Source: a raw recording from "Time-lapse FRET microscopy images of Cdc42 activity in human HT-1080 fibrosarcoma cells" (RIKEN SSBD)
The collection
Human HT-1080 cells carrying one FRET biosensor each, Raichu-Cdc42 (11 recordings) or Raichu-Rac1 (8), were replated on collagen-coated glass for about 1 hour and imaged during spontaneous random migration. It was made to relate local GTPase activity to movement of the cell edge.

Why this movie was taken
It is one of the Raichu-Cdc42 recordings, not chosen for what it shows. The cell is untreated, in 10% serum. Widefield, 60x oil. Both panels show the same field at the same time. Left, grey: CFP + FRET emission, the amount of membrane-targeted sensor, not activity. Right: FRET/CFP ratio, reporting Cdc42 activity, from blue (1.51) through green and yellow to red (2.08); brightness follows sensor intensity and very dim areas are black. Each panel is 98 µm wide (0.329 µm per pixel). There are 121 frames; the interval is uncertain (archive 10 min, about 1 min inferred as more likely), so use frame numbers. Background was subtracted and channels smoothed; bleaching was not corrected, so slow whole-cell colour drift may be technical. Fine speckle is noise, and ratios at dim edges or on debris are unreliable.

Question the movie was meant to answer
How, if at all, does local Cdc42 activity relate to protrusion and retraction of the cell edge?

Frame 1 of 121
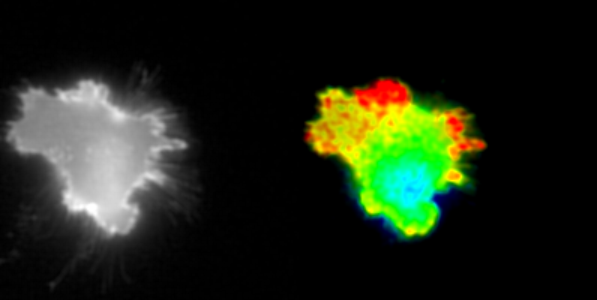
This HT-1080 fibrosarcoma cell, crawling on collagen without an imposed gradient, must choose its own front. Cdc42 helps by cycling between GDP- and GTP-bound forms: GEFs load it and GAPs switch it off. From other work, active Cdc42 drives actin assembly through N-WASP–Arp2/3 and formins, while PAK and MRCK tune adhesion and myosin contraction. Raichu-Cdc42 reports the local balance of GEF and GAP activity at the membrane, and the movie will test whether that balance tracks edge advance or withdrawal.

The cell is already spread and unevenly polarised. Cdc42 activity peaks in a ruffled lobe on the broad, flat side and in a separate cluster of pointed projections, is moderately high across the rest of the broad sheet, and is lowest over the thick cell body, probably around the nucleus. There the sensor is plentiful but the ratio low, so amount alone does not set the pattern, although internal membranes and out-of-focus light may lower it. The narrow end has only a modestly active rim. Fine fibres radiating from it and from the spiky flank are probably retraction fibres left by withdrawing membrane, though some could be filopodia. Several edges therefore seem to compete as fronts; one frame cannot show which are advancing.

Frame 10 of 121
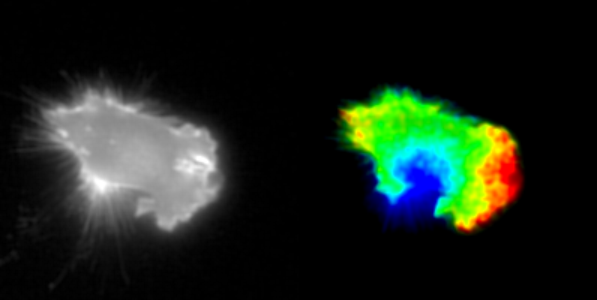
The cell has settled its competition between fronts by turning the former spiky flank into a single leading lamella. Between frames 3 and 9 its separate projections widened, the gaps between them filled and the edge advanced roughly 13 µm, with Cdc42 activity already high and climbing further as it moved. Activity was raised there before the sheet formed, which fits Cdc42 helping to seed branched actin, probably together with Rac, and then being reinforced.

The other edges lost. The broad sheet withdrew more than 10 µm by frame 3, starting from high activity that eased as it pulled in, so active Cdc42 alone does not guarantee protrusion. The ruffled lobe kept extending briefly while its interior lost activity, then shrank to spikes and collapsed by frame 10. The narrow end lost its active rim by frame 7, before most of its withdrawal, and became the low-activity rear, trailing fibres still stuck to collagen. Myosin contraction probably pulls it in. Because the front stays high while the rear falls, uniform bleaching cannot explain this steeper gradient.

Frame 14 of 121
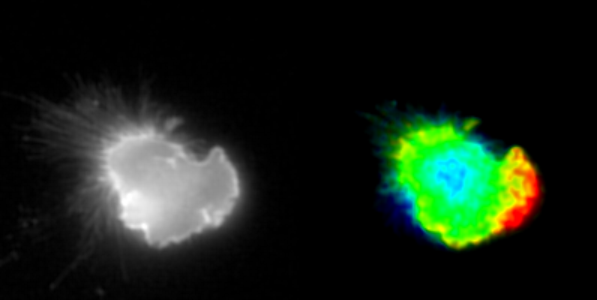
The cell is pulling in its body behind the new front, so it shortens and rounds up. The corner opposite the lamella withdraws about 20 µm while the front gains 6–8 µm, leaving a dense fan of retraction fibres still anchored to collagen. Myosin contraction and adhesion release probably drive this. That corner, more active than the flank I called the rear, is now the main trailing edge. It loses Cdc42 activity over frames 10–12 while moving only 2–3 µm, then collapses by frame 14; the compacted rear rim is moderately active again by then, so activity there does not stop retraction.

Cdc42 stays highest at the leading edge, but this zone shrinks. Beside it, one shoulder goes the same way: its activity falls over frames 10–12 while it barely moves, and it caves in at frame 13, leaving a narrower lobe. The neighbouring flank spreads with high activity, then fades to moderate by frame 14. The sensor-rich fold on the lamella, probably a dorsal ruffle, never marks the activity peak. The ratio over the cell body rises, perhaps partly because thickening mixes signal from different depths.

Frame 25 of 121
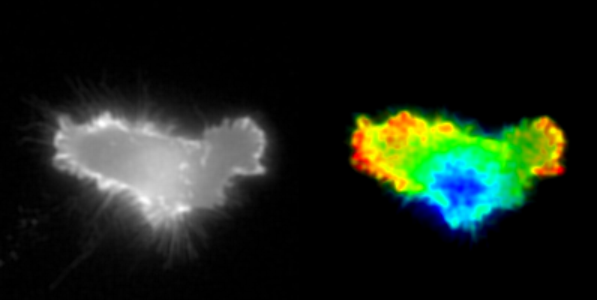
The cell abandons its single-front polarity and ends stretched between two opposed fronts. The corner I called the main trailing edge reverses: its moderately active rim pushes out a pointed projection by frame 16, then widens and advances about 15 µm in all. It grows back over collagen still carrying its retraction fibres, perhaps reusing surviving adhesions, and Cdc42 activity climbs as it extends. Meanwhile one end of the old front grows into a lobe that advances about 14 µm the opposite way; its activity rises with it to a peak near frame 21, and eases as it slows by frame 25.

The lower edge makes a third bid, advancing roughly 9 µm with high activity by frame 18. By frame 21 its activity has dropped while its tip remains extended; it then collapses, leaving a low-activity edge with new retraction fibres. The middle of the old front likewise dims before withdrawing. Here Cdc42 loss precedes retraction, so GEF input probably fails, or GAPs win, before contraction dominates. The gains elsewhere argue against bleaching; competition for shared regulators or membrane tension could link them.

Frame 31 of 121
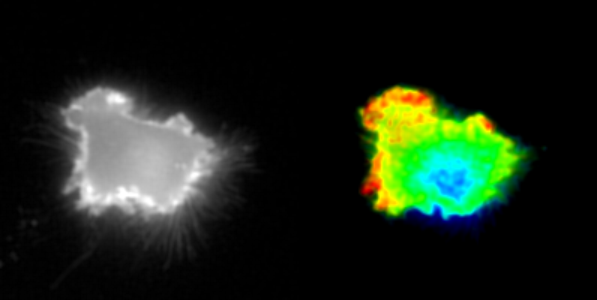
The cell breaks its two-front deadlock by giving up the remnant of the old front. Cdc42 activity at that lobe falls over frames 25–27 while its outline barely moves; the tip then retracts about 15 µm, nearly half of it between frames 28 and 29, leaving retraction fibres. This repeats the loss-then-retraction order, probably as adhesions yield to myosin tension once actin assembly weakens. The sensor-rich fold forming beside the lobe at frame 27 has only moderate activity and is probably a ruffle or slack membrane.

The opposite front divides the same way. Its central tip dims by frame 27 and withdraws, while the highly active corners on either side push out about 7–8 µm each. One becomes a rounded lobe whose advance slows from about 2 to under 1 µm per frame after frame 28, with no drop in activity. High Cdc42 therefore marks protrusion-competent membrane without fixing its speed. On the shoulder near the collapsed lobe, a small bump gains activity and becomes a projection by frame 31, perhaps another bid. The higher body ratio accompanies shortening, so thickening may contribute.

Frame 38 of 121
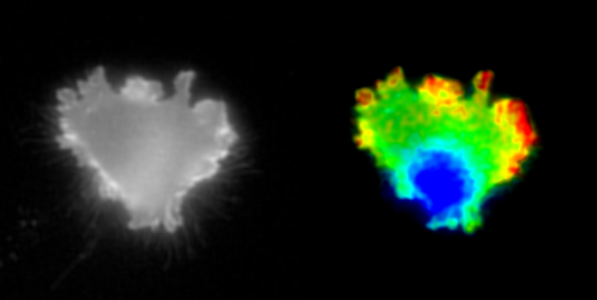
The cell spreads into a fan, rebuilding a front beside the site where the old one collapsed. That site first withdraws slightly; from frame 33 the flank above it gains Cdc42 activity as it moves, and by frame 38 it has broadened and advanced roughly 12 µm. Collapse thus does not exclude a membrane from renewed GEF activation. The bump becomes an active finger that extends about 12 µm by frame 35 but never widens, perhaps lacking Rac-driven branching. Between it and the older lobe, another active lobe grows from frame 36.

The corner on the other side loses activity sharply at frame 34, having withdrawn less than 1 µm, then pulls in about 7 µm by frame 37: loss before retraction again. Meanwhile the lower edge advances about 4 µm with only moderate activity, then splits into a dim, narrow tail: modest extension does not require peak Cdc42. The older lobe loses interior activity and frays into spikes, a pattern that preceded collapse before. The body ratio falls as the cell spreads, consistent with a thickness contribution.

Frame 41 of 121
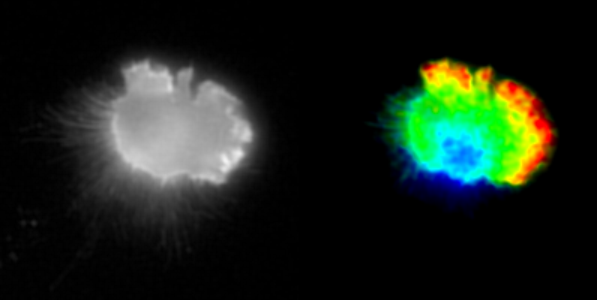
The cell resolves its fan into one broad leading side by losing the older lobe and the tail. The lobe's spiky tips drop to moderate Cdc42 activity at frame 39, before most of their retreat, then that flank withdraws nearly 20 µm. This bears out the earlier warning and adds another loss-then-retraction case. The tail dims too, but holds until frame 40, then retracts about 12 µm in one interval, and the low-ratio body moves about 9 µm toward the front. Such a delayed, sudden release suggests adhesions failing under myosin tension; dense retraction fibres mark where the membrane was attached.

On the opposite side, the rebuilt front advances about 5 µm beneath a nearly continuous high-Cdc42 rim, and the neighbouring lobe widens and extends similarly. The finger still stays narrow and barely advances despite its active tip. The front begins moving before the tail releases, but gains most of its distance, about 3.5 µm, in the release interval itself. Release therefore did not start the advance, though it probably freed the cell to move. The body ratio jumps exactly as the cell compacts, favouring a thickness effect over widespread Cdc42 activation.

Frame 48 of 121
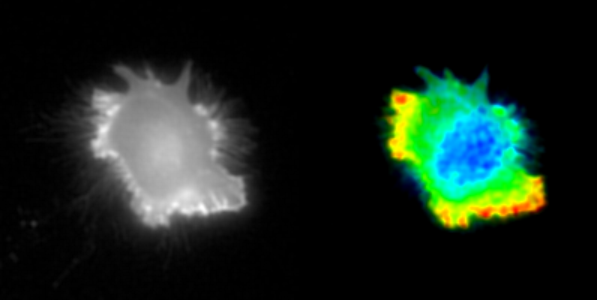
The cell reverses its polarity: it loses both recent fronts and protrudes from the two margins that had just retracted. On the flank vacated by the older lobe, the rim gains Cdc42 activity at frame 42, holds its place for about three frames, then pushes out about 6 µm. The former tail edge starts with a small, moderately active projection. It then broadens and advances about 12 µm, with high activity climbing as it moves and spreading along it from the neighbouring, still active corner of the rebuilt front. Both regrow over collagen bearing retraction fibres, so recent retraction leaves no lasting block.

The rebuilt front gives way over the same frames, so which change comes first is unclear. It stops advancing and starts to dim at frame 43, creeps back about 3 µm as it fades through frame 46, then withdraws another 7 µm by frame 48, again loss before most of the retraction. The top lobe and finger also dim but remain as anchored spikes, so the lag varies, probably with adhesion strength. The overlap fits competition for shared GEFs or actin regulators. The body ratio falls as the cell spreads but stays low after this collapse, so thickness is not its sole determinant.

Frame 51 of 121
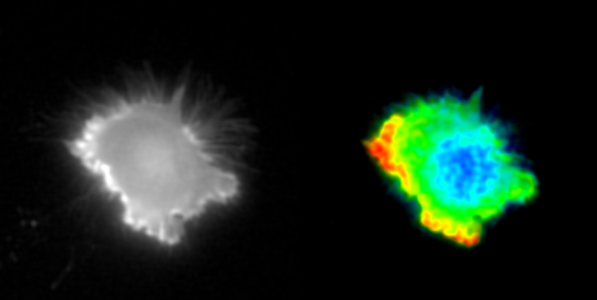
The cell is consolidating its scattered protrusions into one leading side, between the left flank and the lower edge. The flank lobe advances about 7 µm and the lower lobe about 6 µm, both with high Cdc42 activity. The concave margin between them gains activity while advancing a few micrometres, leaving a nearly continuous active rim by frame 51. This rim grows across old retraction fibres.

Activity also shifts along the edge. On the flank, the peak moves from the upper corner toward the new lobe; the corner dims and withdraws together over frames 50–51, so no order is visible there. At the opposite end, the lower edge and its corner lose activity over frames 49–50 while retreating only about 1 µm, then withdraw and round up at frame 51, which does follow the loss-then-retraction order. GEF activity probably spreads or relocates laterally, with myosin pulling in unsupported margins, though competition for shared regulators remains a guess. The low-activity top spikes mostly retract into fibres.

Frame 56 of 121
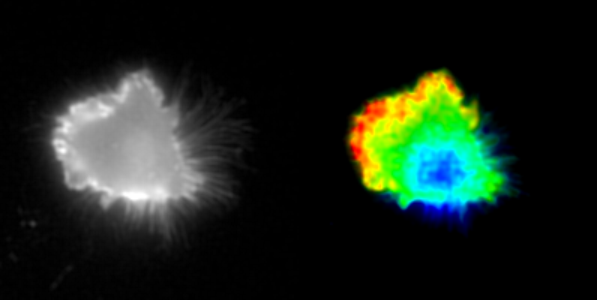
The cell rotates its polarity rather than keeping its left flank to lower edge rim, which was transient. The front now spans the flank and the top. At the top edge, a small Cdc42-active patch appears at frame 52 with almost no advance, then widens and pushes out about 9 µm by frame 56, growing back over old retraction fibres. Here activation comes first, consistent with local GEF recruitment seeding Arp2/3 assembly. The flank's collapsed upper corner also reactivates and spreads, and by frame 56 the two fronts share one active rim.

The lower lobe begins to dim at frame 52 and has faded by frame 53 with its tip still in place; it slips back about 2 µm at frame 54, then another 7 µm by frame 56, probably as adhesions yield to myosin. The dim opposite corner had withdrawn by frame 53. The new rear is sensor-rich yet low in ratio, so membrane piling up there does not mean activation. The top patch lights up before the lower lobe retracts, so collapse cannot be the trigger, but the two activity changes start together, as competition for a shared activator would predict.

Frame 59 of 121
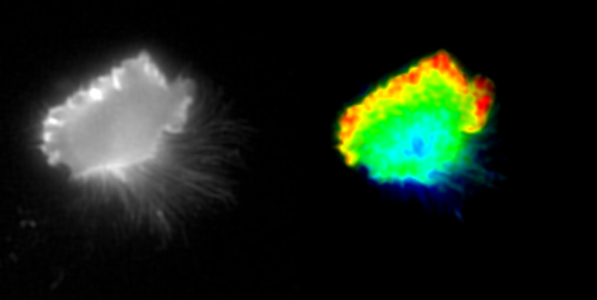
The cell turns its shared active rim into real forward movement: the front advances, the rear releases, and the low-ratio body shifts roughly 10 µm toward the front. The top gains about 5–6 µm and the notch between top and flank fills in. The flank gains about 3 µm even as its peak activity eases, so edge advance need not follow the peak.

Beside the top, a small, moderately active spur becomes strongly active at its tip by frame 57 and widens into a lobe reaching about 6–8 µm outward over old retraction fibres. The tip's first ratios are uncertain because it is dim, but high activity persists as the lobe fills, consistent with sustained GEF input.

The rear corner keeps modest activity through frame 57, then retracts over 10 µm, mostly by frame 58, leaving many fibres. This supports myosin-driven adhesion release, without a clear preceding Cdc42 drop. The body ratio rises as the cell compacts, so thickness may contribute.

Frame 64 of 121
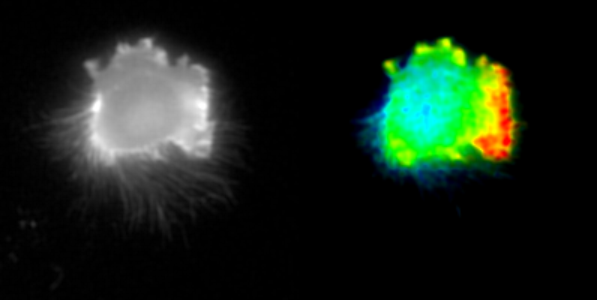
The cell turns its polarity again, making the lobe that grew from the spur its dominant front and giving up the flank. The notch between the lobe and the top fills by frame 60. The lobe then moves about 8 µm outward and spreads about 10 µm along the side toward the old rear corner, crossing retraction fibres beneath a sustained high-Cdc42 band. Sustained GEF input there probably keeps actin assembly going.

The flank fades stepwise over frames 59–61 while its outline holds, narrows to a dim point at frame 62, and has retracted over 10 µm by frames 63–64. This is a clear loss-then-retraction case, with myosin probably overcoming the last adhesions. The lobe was already highly active before the flank dimmed, so flank collapse did not trigger it; competition for shared regulators remains possible.

The top edges forward about 4–5 µm while its activity falls, and it frays into blunt projections, so advance can briefly outlast peak Cdc42. The body ratio rises as the flank collapses, again fitting thickening. A moderately active patch also persists on the compacted rear rim.

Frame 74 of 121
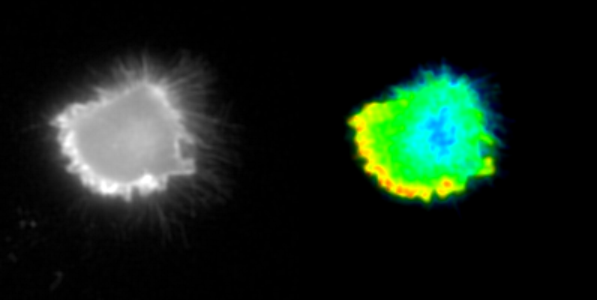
The cell makes a near-complete about-face, turning its compacted rear rim into the front. The moderately active patch noted there is where it starts: two bumps push out by frame 66, then merge into a broad lamella that advances about 8–11 µm over old retraction fibres. Here extension begins at moderate Cdc42 activity, and the rim reaches its peak only by frames 71–73. Cdc42 may therefore mark and reinforce a growing edge as well as seed it, probably through actin- or Rac-linked feedback on GEFs.

The old front is still highly active when this starts, so its collapse is not the trigger. It splits as its middle dims stepwise from frame 66, pulling back only 2–3 µm by frame 70 before it collapses. The upper lobe still extends through frame 68, dims over frames 70–71 while slipping back about 2 µm, then retracts about 14 µm by frame 74, leaving fibres: loss before retraction again. The top dims by frame 66 well before it withdraws. The body ratio climbs to frame 69, then falls back even as the cell compacts, so thickness cannot be its sole determinant.

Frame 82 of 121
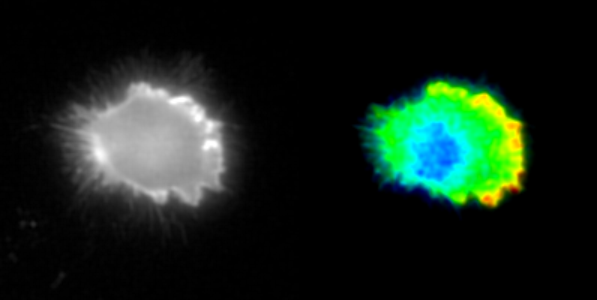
The cell reverses again, so the about-face I described was short-lived: the flank opposite that new lamella takes over as front. Small, moderately active patches there at frames 74–75 strengthen as the edge begins advancing, then merge into a continuous high-Cdc42 rim by frame 78 and extend about 10 µm over old retraction fibres. Activation and extension proceed together, consistent with GEF input and actin assembly reinforcing each other.

The short-lived lamella is still advancing at high activity when this begins, so its failure is not the trigger. It dims stepwise over frames 77–79 while holding its outline, then retracts about 8–9 µm by frame 82, leaving fibres: another loss-then-retraction case, probably pulled by myosin. The top first withdraws at low activity, then regrows about 4 µm as the active band extends along it.

The compacted rear is sensor-rich but only moderately active. The cell spreads until frame 79 and then compacts, and the body ratio changes little until it drops at frame 82, after most of that compaction, so thickening does not account for the drop.

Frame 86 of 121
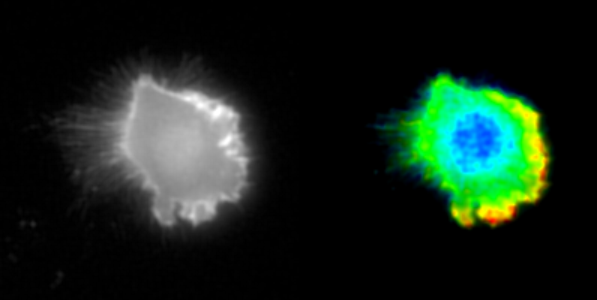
The cell now turns polarity into net movement: the new front advances about 8 µm fairly steadily, while the opposite rear withdraws about 11 µm, fastest between frames 84 and 85, and the low-ratio body follows by roughly 12–14 µm. This rear is the former lamella, which had already lost its peak Cdc42 activity before it began to pull in; what remains is moderate and does not drop further as it retracts. Myosin pull and adhesion release therefore probably set the pace here, rather than a fresh local loss of Cdc42 activity. Dense retraction fibres mark the vacated collagen.

Cdc42 remains high in a thin band along the front, though its upper part eases after frame 84 while that edge keeps advancing. Activity is strongest toward the lower edge, where a small, moderately active spike widens into a lobe extending about 7 µm and becomes more active as it grows. This again suggests that protrusion and GEF input reinforce each other. The sensor-rich folds behind the front, probably ruffles, are not the activity peaks.

The top corner dims by frame 86 but holds its position as a point, perhaps still anchored.

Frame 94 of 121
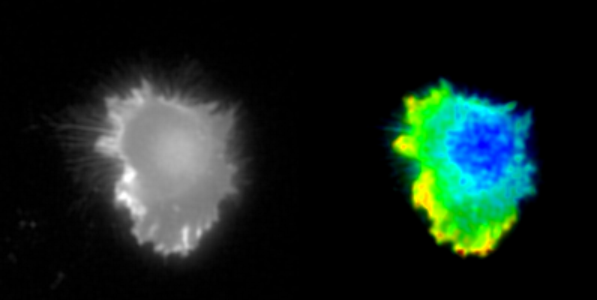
The cell turns its polarity again, ending the forward run: the right-hand front shuts down while the lower edge and former rear take over. The two lower lobes merge by frame 87 and advance about 11 µm as one sheet. High Cdc42 activity then spreads from this sheet up the adjacent left flank over frames 89–93, as that margin moves outward. Lateral spread of GEF input with actin feedback could explain this.

The compacted rear rim, moderately active throughout its retraction, protrudes again. Small spikes appear by frame 87, gain activity and become blunt lobes that reach about 6–7 µm over old retraction fibres by frame 94. They start while the old front is still active, so its failure is not the trigger.

The old front advances until frame 88, loses activity in patches over frames 88–90 with little retreat, frays into spikes, and withdraws steadily, about 8 µm in all by frame 94. Its slow peeling, unlike the abrupt releases seen earlier, suggests adhesions giving way piecemeal. At frame 94 the ratio drops across the whole cell at once, body and opposite edges included, so the new front's apparent easing there cannot be read as a local loss of Cdc42 activity.

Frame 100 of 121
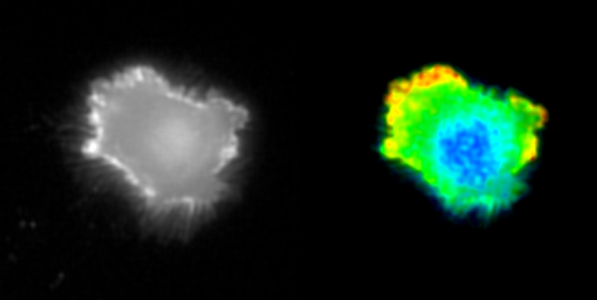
The cell turns away from the lower edge, so the takeover I described was brief. It now protrudes from the upper left and from the old right-hand front, which had shut down only temporarily. The lower sheet has clearly lost Cdc42 activity by frame 95 with under 1 µm withdrawn; it fades further as it pulls in about 5 µm by frame 97, then about 10 µm more by frame 100, leaving dense fibres: loss before retraction again, probably through myosin pull. The adjoining left flank dims from frame 96, just before caving into a smooth, sensor-rich margin.

The left lobe extends about 6 µm to a highly active tip by frame 97, then stalls and eases. The activity peak moves to the upper-left corner and top, which advance roughly 5–7 µm as gaps between lobes fill. On the right, small patches gain activity as they broaden into lobes extending about 5 µm by frame 100, perhaps using surviving adhesions.

The body ratio jumps at frame 95 without compaction, but much of this is the whole cell recovering from its one-frame dip, probably an optical or global change rather than local signalling. The lower sheet stays dim through that recovery, so its loss is local.

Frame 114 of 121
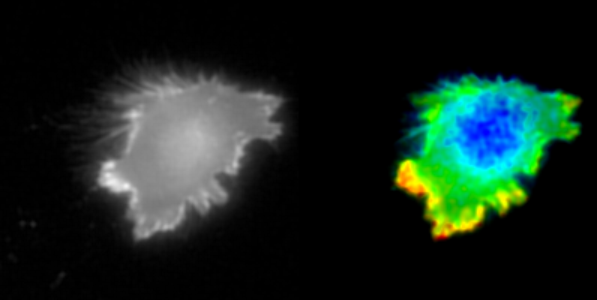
The cell reverses again, handing its upper-left front first to the right side and then to the lower edge it had just abandoned. High Cdc42 activity spreads along the margin between top and right lobe as that notch fills by frame 105. The lobe advances about 12 µm by frame 112, then drops to moderate activity with its tips still extended.

The upper-left flank dims by frame 105 and the top by frame 106, both largely before retracting. They then withdraw over 10 µm, leaving dense fibres: loss before retraction again, probably through myosin pull.

Below, a tongue appears at modest activity by frame 105, before that collapse, then advances about 12–13 µm and broadens. Its activity climbs throughout and is highest at frames 112–114, again favouring actin feedback onto GEFs over pure Cdc42 initiation. Beside it, a bump starts out at moderate activity, becomes highly active as it extends about 9 µm by frame 112, and is still lengthening at frame 114; it is both sensor-rich and highly active, unlike earlier folds.

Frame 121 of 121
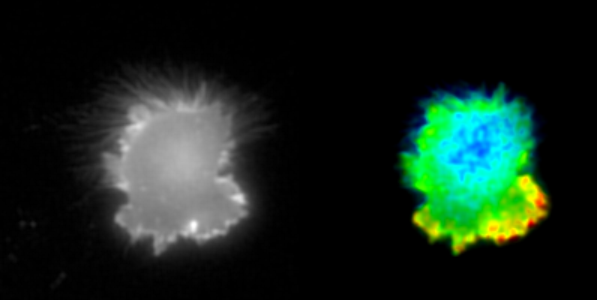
The cell ends the movie committing to the lower edge and giving up the right lobe. That lobe's remaining Cdc42 activity disappears by frame 115 with little retreat, then it frays and retracts about 15 µm, mostly over frames 116–119, leaving fibres: again loss before retraction, probably as myosin overcomes weakening adhesions.

Below, separate active fingers merge into a broad lamella that advances about 10 µm as its gaps fill. The activity peak shifts from the tongue's tip toward this lobe, while the tongue's outer corner pulls in. The sensor-rich bump extends another 3 µm, fades over frames 117–119 with its tip nearly held, then shortens about 6 µm. The upper-left corner, already at low to moderate activity, withdraws without a comparable drop. The body ratio rises with compaction, so thickness may contribute again.

Across this one cell, high Cdc42 usually accompanies growing edges and often falls before they retract; advance speed follows it only loosely, and not every withdrawal follows a fall. Correlation alone cannot show that Cdc42 causes either.

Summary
Cdc42 cycles between GTP- and GDP-bound states under GEFs and GAPs. From other work, active Cdc42 promotes actin assembly, while myosin and adhesion turnover pull in unsupported edges. This HT-1080 cell, without an imposed gradient, repeatedly built and abandoned fronts. It turned a spiky flank into one lamella (frames 3–9), stretched between opposed fronts (14–25), and spread into a fan (31–38). It then reversed (41–48) and rotated its front through the flank and top (51–56) to the spur-derived lobe (59–64). Two about-faces followed (64–74, 74–82), then a coordinated forward run (82–86). Leadership then passed to the lower edge (94), the upper left and right (100), the right (112) and the lower edge again (121). The cell centre travelled about 200 µm in all but ended only about 27 µm from its start: polarity was transient, yet gave some net displacement.

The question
The movie answers it partly. Edge and activity are linked: the most active margins advanced in about 90% of cases, the least active in 17%. Among advancing margins, speed rises only weakly with activity, from about 0.9 to 1.4 µm per frame. Activation sometimes comes first (42–45, 52–56), but elsewhere extension starts at moderate activity and the peak comes later (66–73, 105–114). Overall, activity matches edge velocity best one to two frames later, here and, at one frame, in three sibling cells; a gradient rising with distance from the body gives much the same lag, so this order is not proven. Cdc42 peaks after edge velocity in other cells too [PMC10297213]. Of margins that held still before retracting, 74% first lost activity, against 25% of margins that stayed; two sibling cells agree (81%) but one does not (22%). In stimulated fibroblasts Cdc42 stayed active during retraction [PMC4766498], so the order is not universal. Exceptions here: a sheet began withdrawing while active (1–3), a lobe slowed at unchanged activity (25–31), some edges advanced as activity eased (57–59, 84–86), and a rear corner and a former front withdrew without a fresh drop (57–59, 82–86). The drop at frame 94 is cell-wide and not a local event. Correlation and an uncertain interval cannot establish causation.

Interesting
1. Retracted margins regrow readily over retraction fibres (14–25, 64–74, 88–94), but their residual activity does not predict which will: in recently retracted, still margins it shows almost no correlation with later advance. Surviving adhesions or released tension may matter more than a Cdc42 memory. Regrowth: fairly sure; absence of a simple activity memory: moderately sure; mechanism: speculative. Test by imaging paxillin and GEFs, and cutting the fibres with a laser.

2. New protrusions can begin before the old front dims (56–59, 74–79, 86–89), though in other handovers the two changes overlap (42–46, 52–53). New fronts may draw away shared regulators or raise membrane tension, rather than fill a vacancy; in neutrophils, tension limits secondary fronts [PMC4900667]. Order: moderately sure; competition: a guess. Test by photoactivating Cdc42 or Rac at one edge while measuring activity and tension opposite.

3. After activity falls, margins can hold, then withdraw abruptly (25–30, 38–41, 59–63) or peel back slowly (88–94). Adhesions may set this lag, with myosin driving release. Delay: fairly sure in these cases; cause: probable, untested. Test with adhesion and myosin imaging, traction measurements, varied collagen density and partial myosin inhibition.

